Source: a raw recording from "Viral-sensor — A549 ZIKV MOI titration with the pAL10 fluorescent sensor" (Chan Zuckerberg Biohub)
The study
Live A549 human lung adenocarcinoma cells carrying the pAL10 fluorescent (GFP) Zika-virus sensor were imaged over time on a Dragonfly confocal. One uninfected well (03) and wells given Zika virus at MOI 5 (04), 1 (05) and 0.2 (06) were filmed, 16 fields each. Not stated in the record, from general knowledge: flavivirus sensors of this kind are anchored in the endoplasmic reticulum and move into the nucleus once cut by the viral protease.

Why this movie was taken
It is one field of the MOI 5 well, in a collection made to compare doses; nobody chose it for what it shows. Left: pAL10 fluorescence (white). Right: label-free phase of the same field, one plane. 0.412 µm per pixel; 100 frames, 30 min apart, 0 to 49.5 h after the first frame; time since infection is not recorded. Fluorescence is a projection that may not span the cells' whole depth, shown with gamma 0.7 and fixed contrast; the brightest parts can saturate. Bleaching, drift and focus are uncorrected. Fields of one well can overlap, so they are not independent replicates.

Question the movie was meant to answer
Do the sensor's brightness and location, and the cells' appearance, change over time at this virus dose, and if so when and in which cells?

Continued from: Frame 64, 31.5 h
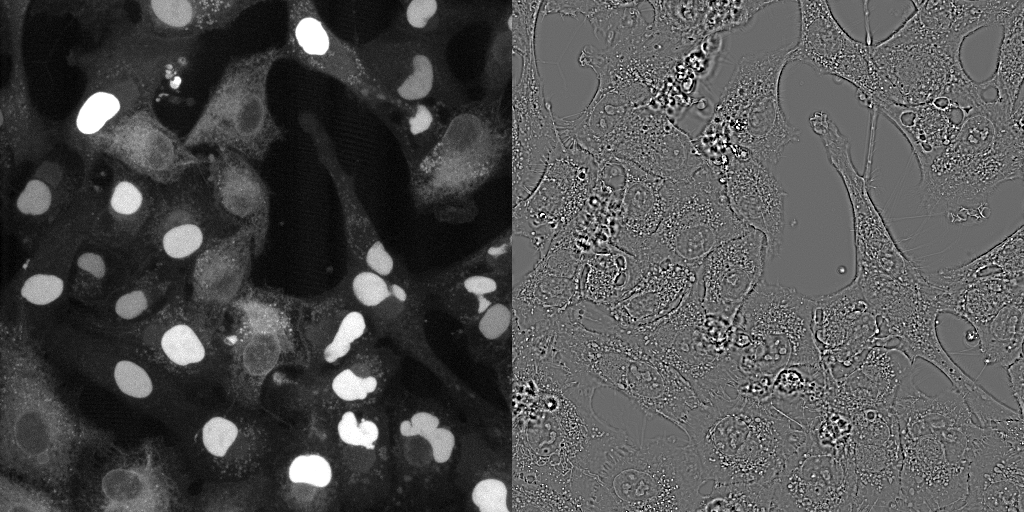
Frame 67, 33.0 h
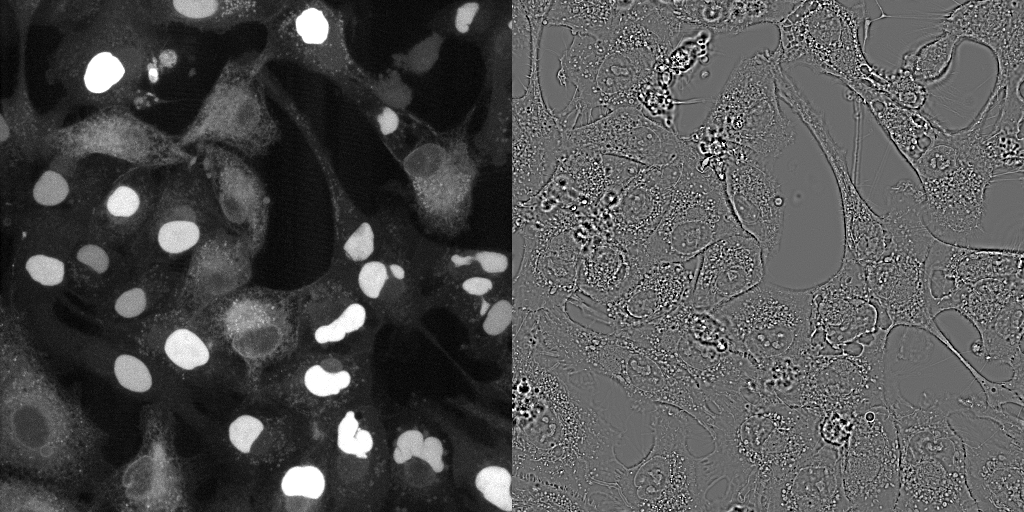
One sensor-filled cell at the upper right is probably dividing, spilling nuclear GFP while its plasma membrane stays sealed. Its moderately bright nucleus, present at 31.5 h, gives way by 32 h to an even, dimmer glow through a polygonal cytoplasm; the cell then withdraws to a triangle trailing retraction fibres and, by 33 h, to two irregular lobes that both keep GFP. I see no chromosome-like mass or neat rounding, so nuclear-envelope rupture before death remains possible. But two GFP-holding bodies fit mitosis better, and the earlier upper-edge cell refilled its nucleus after a similar redistribution.

Other infected cells stay mechanically active. The long protrusion lengthens until it meets the bridging cell by about 32.5 h, enclosing the gap, and its nucleus stays filled. Opposite, an ER-pattern cell advances toward the lower sheet with its nuclear rim intact. The lower sheet's bent nuclei keep their GFP around dim juxtanuclear masses, so that state remains stable here.

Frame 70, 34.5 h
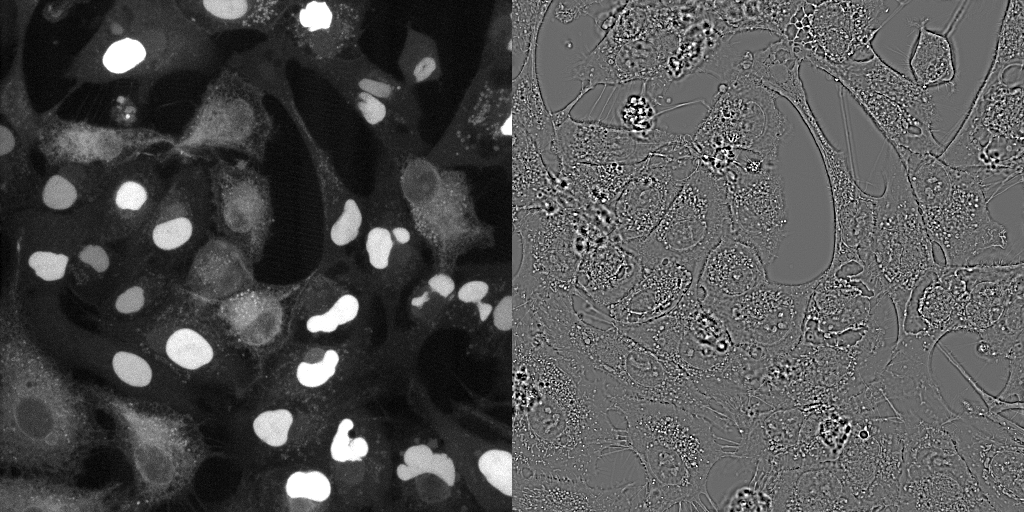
The upper-right cell completes mitosis: two nuclei now refill with free GFP. The two irregular lobes were the daughters. By 33.5 h a nucleus begins to stand out in one, now a small polygonal cell, and by 34 h another appears beside the neighbouring filled nucleus. Re-import as new envelopes form explains this, and shows that an infected cell can still divide well after sensor release.

The bridging cell at the top now looks injured. Its smooth nucleus becomes scalloped amid puncta, and large refractile vesicles surround it in phase, matching the vacuole-like state seen before several deaths, though its GFP stays nuclear.

At the right edge, the neck joining two nuclear lobes thins until one looks nearly separate, probably under organelle or cytoskeletal pressure; both keep GFP. One central ER-pattern cell's nucleus brightens against its cytoplasm, possibly late cleavage, while others keep rims.

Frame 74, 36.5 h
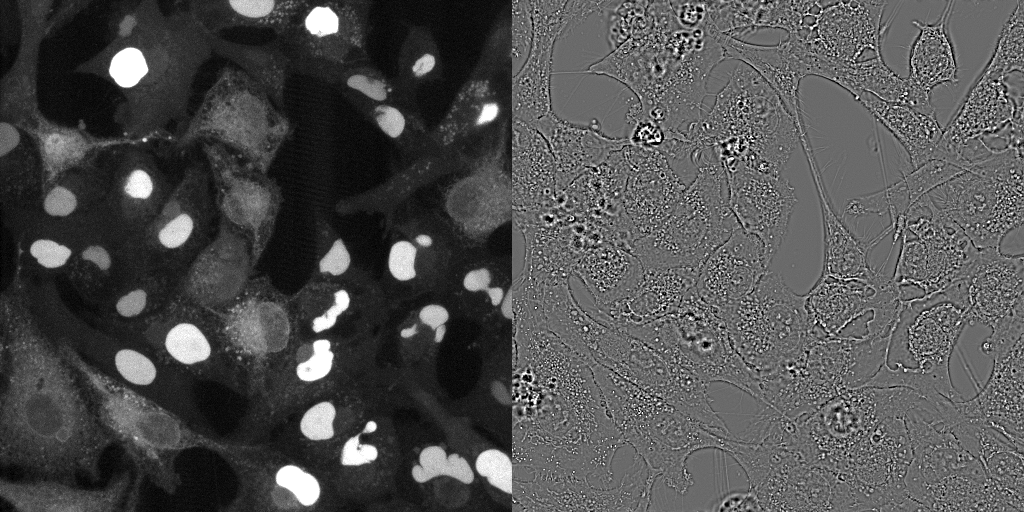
The infected cells stay sealed enough to hold nuclear GFP, but their nuclei are being deformed further, and I see no clear new lysis. In the two adjacent lower-sheet cells with the brightest nuclei, the dumbbell-shaped nucleus abruptly narrows and becomes notched at 36.5 h, while its neighbour's gains a small sensor-poor pit. Nearby, a nuclear neck thins until one lobe is almost detached, and another nucleus acquires a third lobe around its dim juxtanuclear mass. Vacuoles or a compacted replication compartment probably press on these envelopes. The notching resembles nuclei that preceded earlier deaths, but the bridging cell, scalloped at 34.5 h, has a smoother nucleus now despite persisting vesicles, so such damage can be reversible.

The long protrusion thins into a taut strand as the cell's nucleus shrinks to a wedge, suggesting retraction while its tip stays anchored. ER-pattern cells migrate and elongate with rimmed nuclei; the central nucleus suspected of late cleavage at 34.5 h never becomes clearly filled, weakening that reading.

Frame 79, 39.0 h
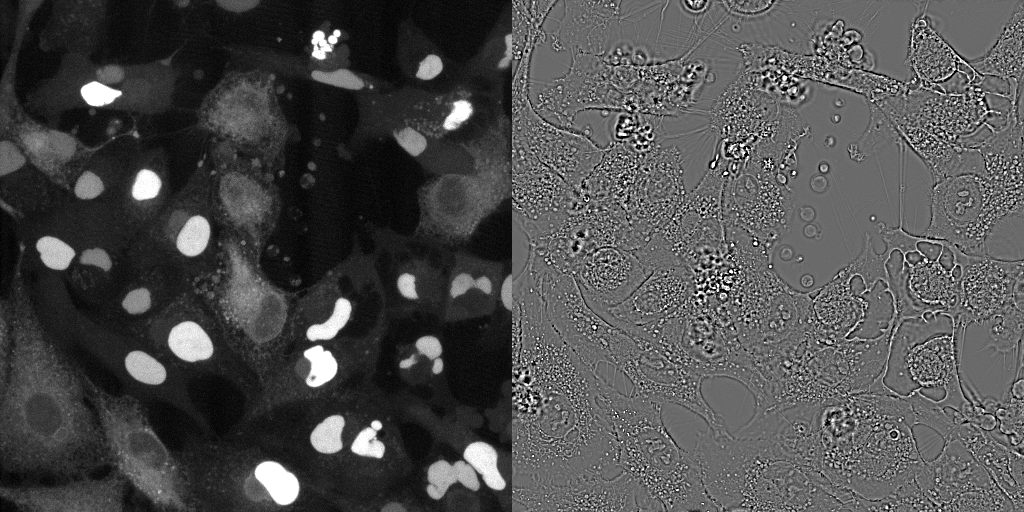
Death now takes three cells, and one of them never clearly moved the sensor to its nucleus. This central ER-pattern cell rounds smoothly by 37 h and bursts into blebs at 37.5 h, leaving refractile debris by 38 h. A dim nucleus therefore does not guarantee survival: protease-poor infection, bystander stress and unrelated death are all possible. The rimmed neighbour below stretches into the vacated space, among vesicles it may be engulfing.

The cell with the taut protrusion also dies. Its wedge-shaped nucleus and the strand are still present at 37.5 h but gone by 38 h, with weakly fluorescent bodies scattered into the gap. The thinning at 36.5 h may thus have been pre-death contraction rather than ordinary retraction.

The vesicle-laden bridging cell is the third. Its intense nucleus, intact at 38.5 h, becomes a cluster of bright spheres by 39 h amid blebs, the clearest apoptosis-like fragmentation so far, so vacuolation does not commit a cell to simple lysis.

At the right, a vacuolated sheet's dumbbell-shaped nucleus springs a leak: at 39 h it dims while its cell's cytoplasm nearly doubles in brightness. Nuclear-envelope rupture inside a still sealed plasma membrane explains this best. Another vesicle-laden cell, at the upper right, keeps its nucleus, squeezed into a wedge.

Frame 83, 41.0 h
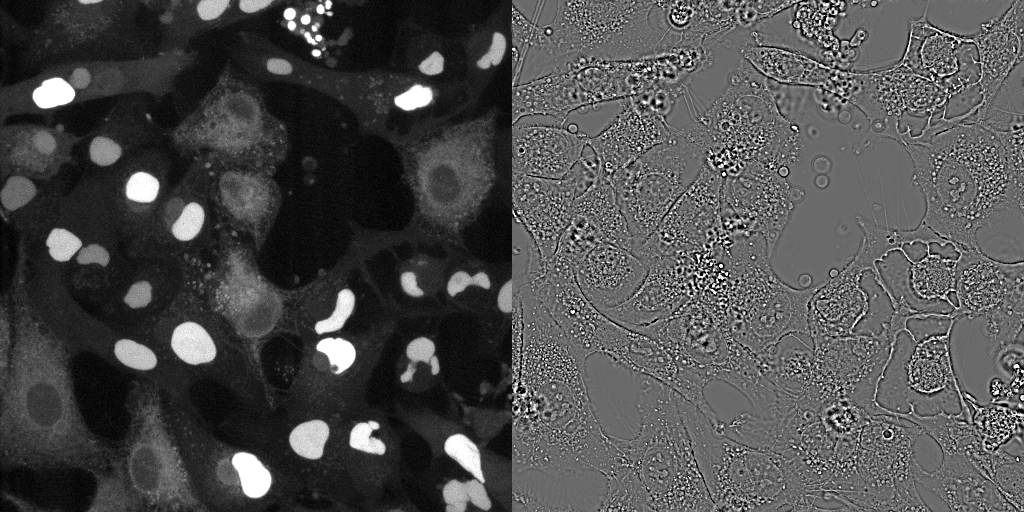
Cell death now shows two patterns of GFP retention. The bridging cell's bright spheres loosen into separate bodies but stay intensely fluorescent through 41 h, so they probably remain sealed; this supports apoptosis, with lysis delayed here. By contrast, a moderately bright nucleus beside the vesicle-laden cell at the upper right disappears between 39 and 39.5 h without leaving comparable bodies. Rapid lysis is likely, although nuclear rupture or mitotic entry is possible. The vesicle-laden cell survives, its nucleus smoother by 41 h.

The leaking dumbbell nucleus reseals: by 39.5 h it is bright again and its cytoplasm dim, and it stays so to 41 h. Rupture and repair within about an hour, as described in mechanically stressed interphase nuclei (PMC8657813), shows that losing nuclear confinement is not immediately fatal.

In the lower sheet, the brightest nucleus's small sensor-poor pit merges with its notch by 40.5 h, leaving a crescent around a dim mass, as if the mass had pushed through the nuclear edge.

One ER-pattern cell at the island's far side is cleaving its sensor late: its nucleus rises from about 1.5 times its cytoplasm at 39 h to 2.5 times at 41 h while the ER signal fades, and the thin strand joining it to a neighbour shortens. Other rimmed cells remain uncleaved and motile; one spreads into the right-hand gap.

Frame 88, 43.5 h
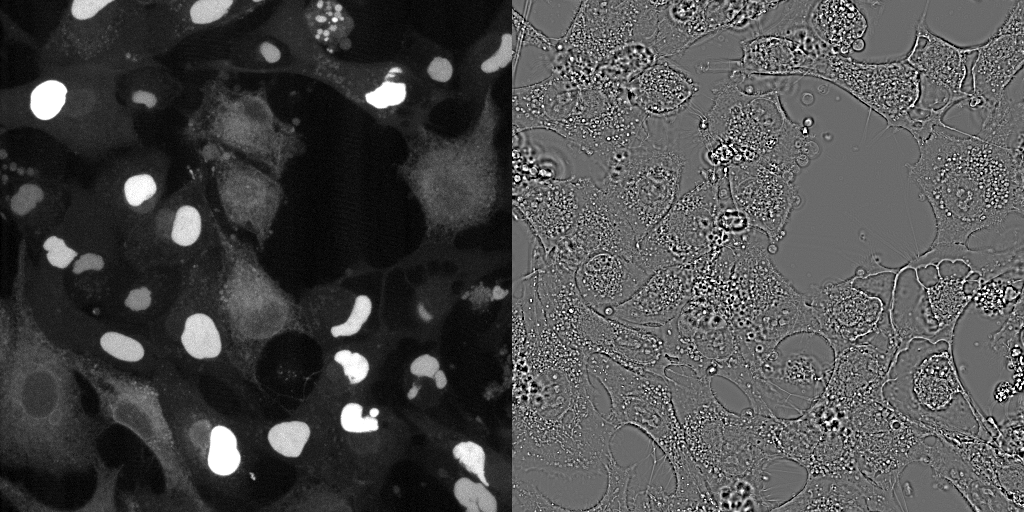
Delayed lysis and fresh deaths now overlap among the sensor-filled cells. The bridging cell's apoptotic spheres stay intense through 42 h, then fade as a group by 43.5 h while its rounded body remains, so membranes that held GFP for about three hours are probably leaking. This supports secondary lysis after apoptosis.

At the right, the dumbbell-shaped nucleus present at 41.5 h is lost by 42 h, about 2.5 h after its earlier rupture was repaired, and refractile, weakly fluorescent debris remains. Its neighbour's nucleus drops out of view at 43 h and returns as a faint crescent at 43.5 h. That cell's scalloped outline persists and its cytoplasm does not brighten, so compression or movement beyond the projected depth is likelier than leakage. At the island's far edge, the late-cleaving cell, its nucleus about three times its cytoplasm at 42.5 h, is lost by 43 h, leaving rounded bodies; late sensor release gave little reprieve.

In the lower sheet, the small GFP-filled sphere beside the notched nucleus persists, sometimes touching it and sometimes apart, so it is probably a detached or narrowly tethered lobe. The right-hand ER-pattern cell's nucleus loses contrast with its cytoplasm, perhaps through late cleavage or overlying ER.

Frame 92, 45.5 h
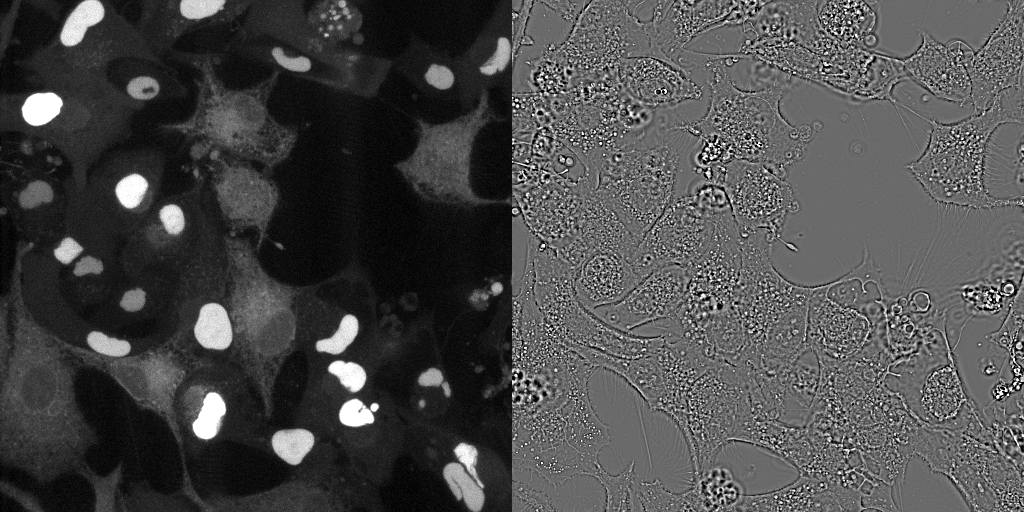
A vacuole-laden cell fails, showing the order in which its barriers break. In the scalloped cell at the right, the faint crescent nucleus is fuller by 44.5 h, so the earlier dimming was temporary, as compression or a shift in depth would give. By 45 h the nucleus is gone while GFP fills the cytoplasm around dark vacuoles; by 45.5 h that glow is lost and the outline has collapsed into debris. The nuclear envelope therefore probably ruptures first, and the plasma membrane within about half an hour.

The vesicle-laden cell at the upper right behaves differently. Its bright nucleus shrinks to a small remnant at 45 h and cannot be seen at 45.5 h, yet its cytoplasm does not brighten and phase still shows an attached granular body. Severe squeezing, or a nucleus carried out of the projected depth as cells pile up, fits this better than rupture or lysis.

In the lower sheet, the brightest nucleus becomes narrow and notched inside a sensor-poor halo, possibly a pre-death state. An upper-left nucleus instead rounds out around a dark inclusion. The right-hand ER-pattern cell contracts, leaving retraction fibres, while the central one keeps its nuclear rim.

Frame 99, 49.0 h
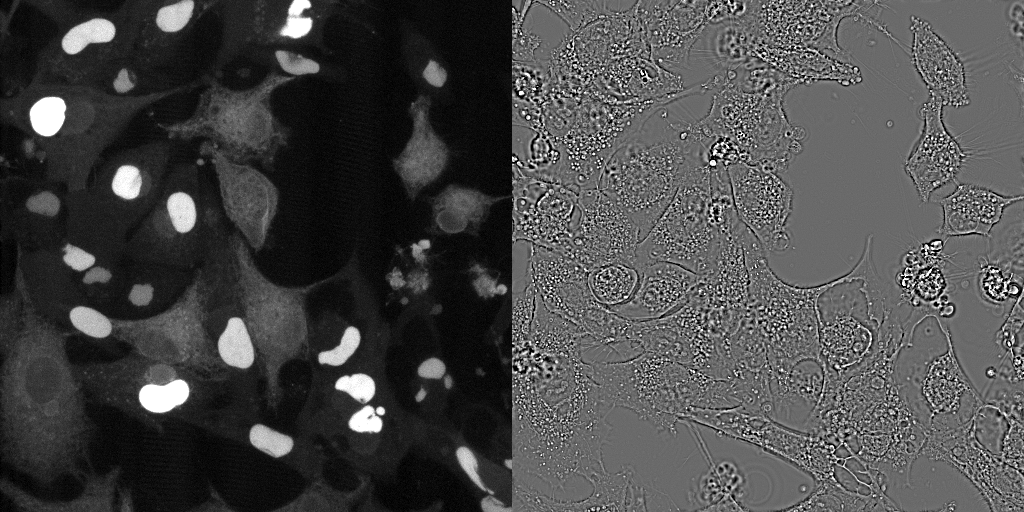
The late ER-pattern population is still proliferating after two days. The right-hand ER-pattern cell, whose contraction I left open at 45.5 h, was entering mitosis: it is round by 46 h, two daughters by 46.5 h, and both flatten from 47 h. By 49 h the lower daughter has a clearly rimmed, dim nucleus, so the loss of contrast at 43.5 h was not late cleavage.

The brightest lower-sheet cell also recovers. Its nucleus folds further at 47 h while its cytoplasm spreads into the neighbouring space; by 48 h it is a smooth bean cupping the dim juxtanuclear mass. Notching with a halo was therefore reversible here, not a pre-death state.

The vesicle-laden cell at the upper right probably survives as well. An intense speck reappears there at 46 h and expands into a lobed, nucleus-like body by 48 h, while the granular cell moves in among its neighbours with a spread edge still attached. A squeezed nucleus returning to the imaged depth explains this best, though another cell's nucleus or an apoptotic body is possible.

I see no clear new lysis.

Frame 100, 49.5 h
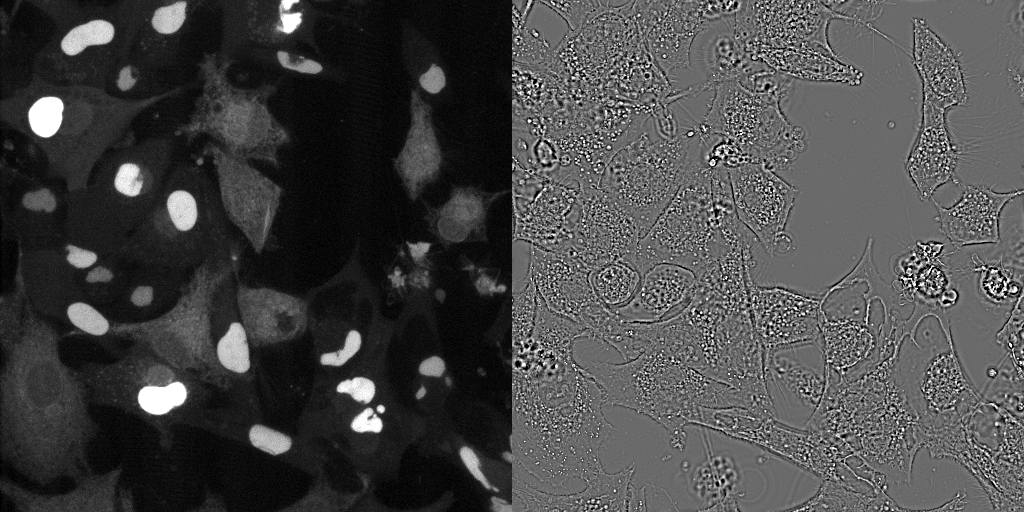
The movie ends with another ER-pattern cell abruptly reorganising, probably to enter mitosis. Bordering the gap beside a sensor-filled nucleus, it was a spread cell with long processes at 49 h; by 49.5 h it has pulled most of these in, leaving a thin upper strand. It is now a compact body with an irregular sensor-excluding patch near one end. Condensed chromosomes would exclude ER sensor this way, and mitotic contraction would explain the speed. But the cell is not fully round, so a vacuole or early pre-death contraction remains possible, and no later frame can settle it.

A filled nucleus in the island gains a dim pit on the side facing its juxtanuclear mass, while the bean-shaped lower nucleus stays smooth. I see no new lysis. Sensor-filled survivors and ER-pattern cells therefore still coexist at the end, so even at this dose neither sensor cleavage nor death became uniform in this field.

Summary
Zika virus makes its NS2B-NS3 protease at the ER. Sensors of this type sit in the ER membrane and release GFP that enters the nucleus once cut. At 0 h nearly all cells hold the sensor in an ER meshwork around rimmed, dim nuclei; two edge cells already look brighter in the nucleus. One of these divides at 6.5–7 h and its daughters' nuclei fill by 9.5–11 h, and most nuclei are filled by 15.5 h, so protease activity probably rises within a few hours of one another. Sensor release does not stop migration or division: filled cells divide at 15–16.5 h, 21–22 h and 32–34 h. From about 17 h nuclei bend around juxtanuclear masses, and from 18–19.5 h some cells show sensor-poor halos or refractile cytoplasm. Deaths begin by 22 h and continue, unevenly, to about 45.5 h. Two ER-pattern cells release sensor late (27–30 h and 38.5–42.5 h); others stay ER-patterned, and one divides at 46–46.5 h.

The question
Partly answered. Location changes clearly: ER network at 0 h, filled nuclei in most cells by 15.5 h, with a rimmed minority to 49.5 h. Filled nuclei also become much brighter than the early cells, but accumulation, expression, projection and saturation cannot be separated. Appearance changes later: halos from about 18 h, blebbing and debris from 22 h, fragmented GFP spheres at 39 h. These changes mostly follow sensor release, although one ER-pattern cell died at 37–38 h. Brightness did not predict death. In sampled frames of two uninfected fields the sensor stayed in the ER to 49.5 h, which supports infection as the cause of filling; a published A549 protease reporter likewise stayed cytoplasmic without virus (PMC5850402). Without an infection stain or time since infection, one field cannot prove that virus caused each change or show a dose effect.

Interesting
1. Nuclei fold around dim juxtanuclear masses, and some later smooth out (26.5 h, 48 h). A compacted replication compartment, known to gather beside the nucleus (PMC10754076), could press on the envelope; organelle crowding or cytoskeletal pull could too. I am confident of the reversible folding, not its cause. Test: image dsRNA, NS3, lamin and microtubules, then depolymerise microtubules.

2. ER-pattern cells persist among filled ones, and one divides after 46 h. They could be uninfected, interferon-protected, poor sensor cleavers or infected late, as two late releases show. The persistence is firm; the reason is unknown. Test: stain envelope protein and NS3 after filming, and block JAK signalling.

3. Nuclear and plasma membranes fail separately. One dumbbell nucleus leaks GFP at 39 h, reseals by 39.5 h and is lost at 42 h; the scalloped cell spills nuclear GFP at 45 h and loses it all by 45.5 h; the bridging cell, also full of vesicles, instead forms GFP spheres that stay intense for about three hours (39–42 h). So vacuolation does not fix the route of death. I am moderately sure, with few cells and 30 min sampling. Test: faster imaging with a lamin marker, caspase-3 and membrane-permeability dyes, plus caspase inhibitors.

